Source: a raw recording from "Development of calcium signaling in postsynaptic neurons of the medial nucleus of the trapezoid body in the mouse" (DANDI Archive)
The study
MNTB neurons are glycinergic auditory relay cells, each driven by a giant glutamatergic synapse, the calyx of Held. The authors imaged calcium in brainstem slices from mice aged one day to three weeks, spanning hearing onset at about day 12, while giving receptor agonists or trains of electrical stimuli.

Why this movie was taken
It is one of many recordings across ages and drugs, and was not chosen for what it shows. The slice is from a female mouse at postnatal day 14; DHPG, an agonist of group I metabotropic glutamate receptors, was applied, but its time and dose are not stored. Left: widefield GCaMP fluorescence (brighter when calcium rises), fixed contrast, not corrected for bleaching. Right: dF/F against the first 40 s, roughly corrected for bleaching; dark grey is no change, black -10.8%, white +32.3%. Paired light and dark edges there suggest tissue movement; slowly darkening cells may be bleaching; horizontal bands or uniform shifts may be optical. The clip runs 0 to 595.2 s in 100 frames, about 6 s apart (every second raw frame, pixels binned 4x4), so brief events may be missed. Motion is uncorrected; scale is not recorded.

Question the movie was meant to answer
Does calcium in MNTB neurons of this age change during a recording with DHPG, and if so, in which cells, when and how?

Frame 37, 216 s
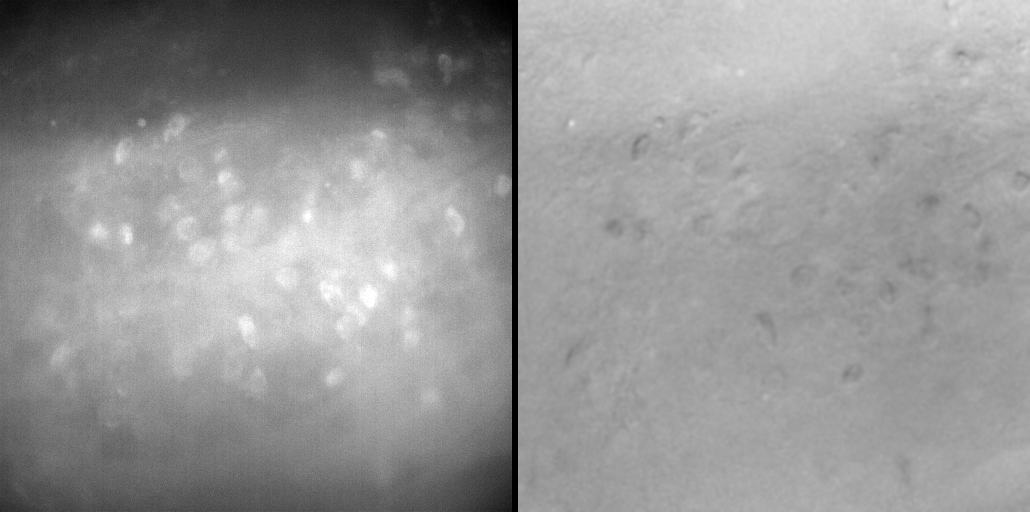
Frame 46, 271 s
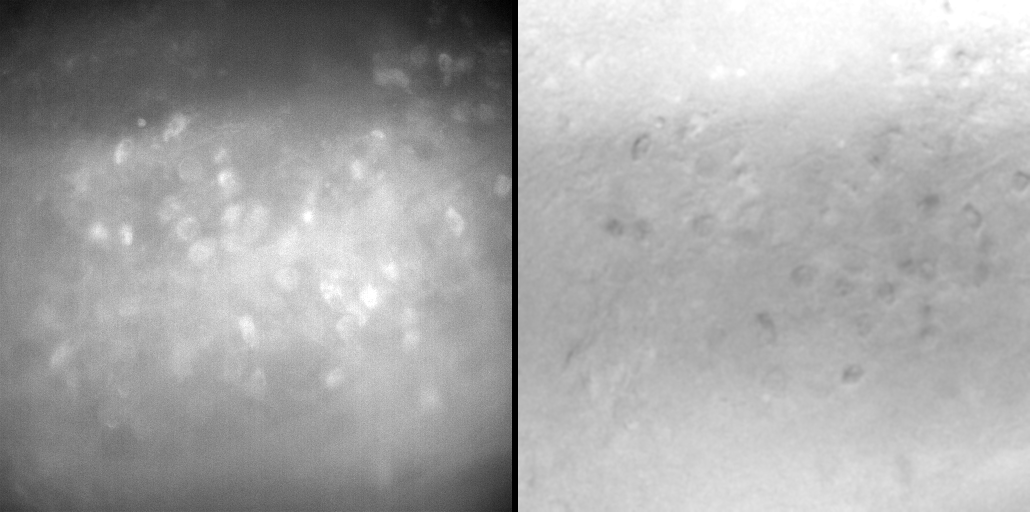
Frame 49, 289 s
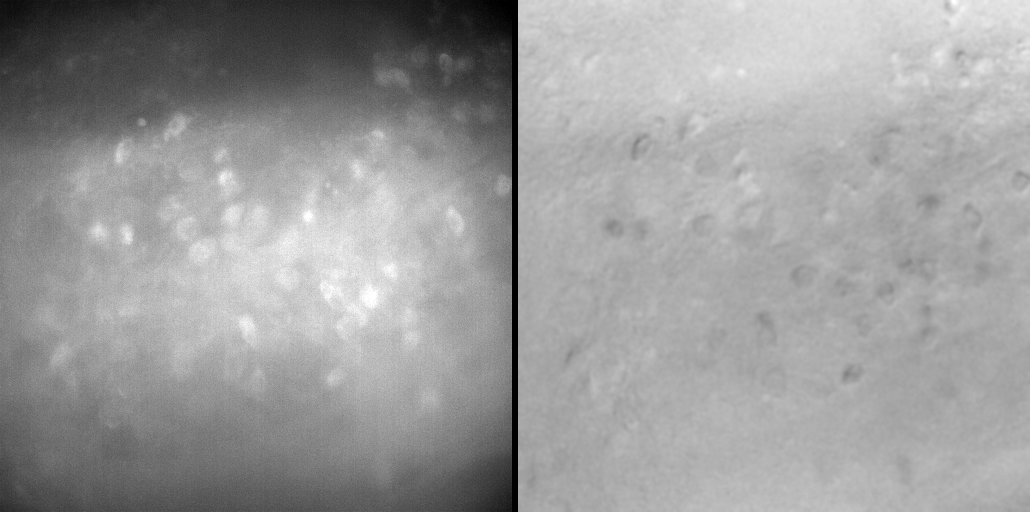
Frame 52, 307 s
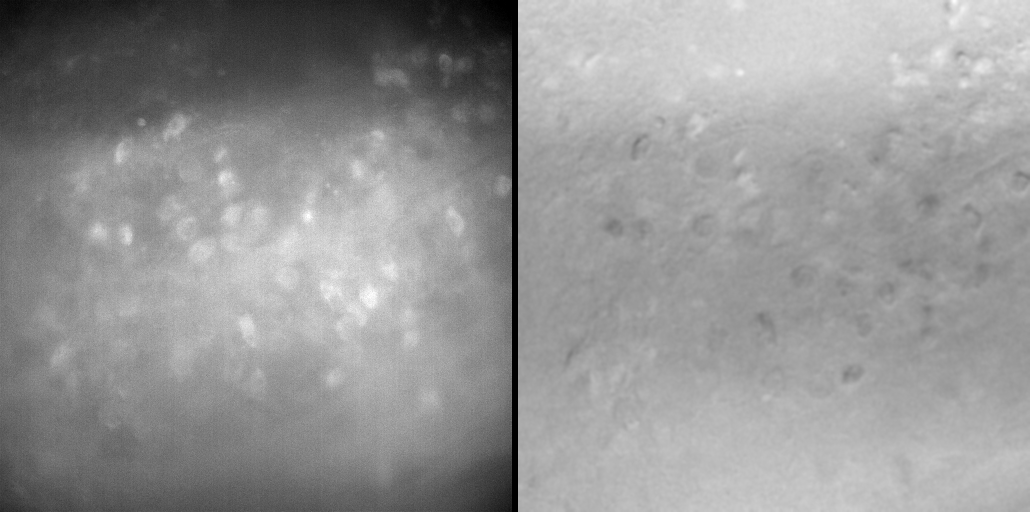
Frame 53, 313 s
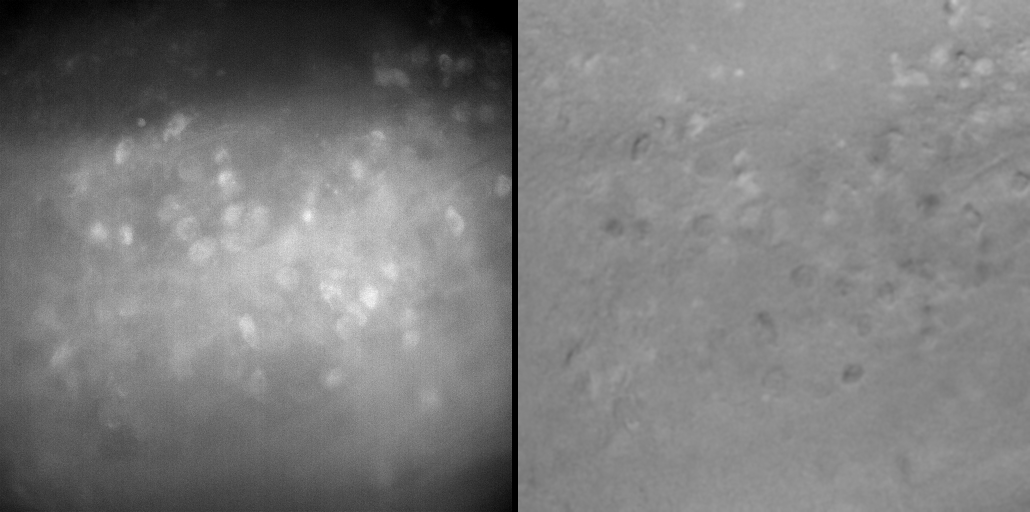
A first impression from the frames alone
One slow, synchronous, non-oscillating somatic rise and recovery in a subset of P14 cells. Seen: whole somata brighten from about 175-200 s, peak near 40% above local pre-rise fluorescence at 318-342 s, and recover by about 547 s. They keep rising while the diffuse light around them falls, so haze does not cause the rise. Known: DHPG activates mGluR1/5, which in other neurons release stored calcium and can open cation channels. Inference: some MNTB cells keep a group I mGluR calcium response two days after hearing onset. The single graded wave fits slow drug arrival or sustained/store-operated entry better than repeated IP3 release.

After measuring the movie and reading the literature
Some young hearing neurons respond slowly to DHPG
In one brain slice from a two-week-old mouse, 17 of 105 cells picked before any change (28 of 85 with a looser choice) brightened slowly and recovered, probably in response to the drug as the source paper already reports, while a uniform glow that is not calcium covered the field.

No vehicle, antagonist or calcium-free movie was available, so what causes the rise, and through which channel, is untested here.

The rise itself is real in this slice. With drift removed, a local ring subtracted, and cells chosen only from frames before the rise, 17 of 105 brighten and recover; a stricter rule gives 15 of 105 where 2.5% is expected. A looser choice that also used peak frames gives 28 of 85. The median rise in selected responders is 39% of local contrast, peaking at 319-337 s, half-decay 84 s. No oscillation is seen at 6 s sampling. The fixed contrast, binning and frame skipping of the clip would not create it.

Two parts of the first account change. The diffuse light is mostly not tissue calcium: it steps up at about 130 s and down at about 301 s by about 80-100 counts in dim and bright regions alike. The paper gave DHPG for 3 min, and a P7 movie has a similar box, so I infer that it marks the drug or fluid switch. Second, the step changes local contrast in non-responders too (-6% on, +4% off), so the extra rise as the haze falls is partly optical.

Against my reading: at 180-210 s downward bumps outnumber upward ones (8 to 2), at 250-295 s it is 11 up to 4 down beyond 8 units, and without bleach interpolation 24 cells fall against 18 that rise. Late in the response the excess is clear (30 up, 6 down). Focus change is the main rival, about 15%. I put a DHPG-driven calcium response at about 75%. Slow drug arrival and store-operated entry cannot be separated.

It repeats in one of two other P14 movies (8 of 14 cells up, 0 down); the other shows 0 of 37 but flickers badly. The P7 movie goes the wrong way (9 up, 28 down of 97) with large drift.

Responders are one-sided (14 of 60 against 2 of 45), in one slice of unknown orientation.

The source paper already reports a P14 DHPG response (7.3%, N=16) with antagonist block. A caution is left: it describes no background subtraction, and here raw values late in the drug period rise 9.6% in non-responders and 10.9% in rings against 12.4% in responders. Whether this recording entered the published averages is unknown.

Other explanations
1. Focus change or tissue swelling, about 15%. FOR: responders cluster on one side; some cells do dip (6 of 104 late, 8 of 104 early; in the looser set 4 down vs 15 up at 250-295 s); fine contrast falls over the movie. AGAINST: no transient in the lateral drift, strong excess of upward bumps late, profiles largely unchanged, 30-60% changes in single cells.

2. Haze or ring-subtraction artefact as the whole cause, about 4%. FOR: the veil changes local contrast by 4-9% and inflates the rise at 301-325 s. AGAINST: veil-on lowers contrast, so the sign is wrong during most of the rise; the decay outlasts it by 200 s.

3. Calcium change from solution exchange, or spontaneous, not via mGluR1/5, about 6%. FOR: no vehicle or antagonist run here. AGAINST: timing, and the authors' block by LY367385 + MPEP in their own recordings (text only).

4. Within a DHPG response: direct store release, store-operated or cation entry, spiking with voltage-gated entry (authors' own caveat), or network glutamate release. None tested; fast repeated release would be missed at 6 s.

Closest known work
Nearest paper opened: PMC13679670, the source. Same tissue, indicator, drug and age; it reports the P14 DHPG response. Left as new: only a responder count and one-sided map in one slice, and the additive light step.

PMC6927941 (opened, passages): mGluR5-dependent slow calcium events up to about 300 s in striatal neurons with store-operated entry; cites 2-APB abolishing DHPG responses in about half of auditory midbrain neurons (Martinez-Galan 2012). Differs: spontaneous, striatal, mechanism tested.

Kushmerick 2004 (PMC6729246, tried, not in the open collection; via citation): postsynaptic mGluR1 in rat MNTB P11-14.

Peng 2020 (source ref 32, not opened): mGluR5 in mouse MNTB P14-21; DHPG spiking in 2/10 cells.

PMC5735122 (abstract only): DHPG engages store-operated entry in cortical neurons.

PMC2699468 (abstract only): a DHPG batch with mGluR-independent effects; not about fluorescence.

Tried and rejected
- Whole-field +15-20% as tissue calcium: rejected, additive and equal in dim and bright regions. In rec_16244104 the diffuse rise scales with brightness (slope 0.28), so the test can show a tissue-like signal.
- The 144-162 s dip as a calcium fall: rejected, shared by non-responders.
- My first count of 28 of 85 as the headline: replaced, because detection used peak frames; unbiased count 17 of 105.
- Spikes at image top and bottom (72, 102, 114, 271 s): banding, ignored.
- Non-responder ratio as bleach correction: recovery then incomplete, +19% at 547 s.
- P21-22 movies as DHPG controls: rejected, may be NMDA.
- Making of the clip: fixed contrast, gamma 1.2 inverted, saturation at most 0.08% of sampled pixels; pixel binning and taking every second frame do not create a 300-s wave in selected cells but could hide brief events. The right panel's bleach correction was not used for cell measurements.
- Literature on DHPG solution fluorescence: none found.

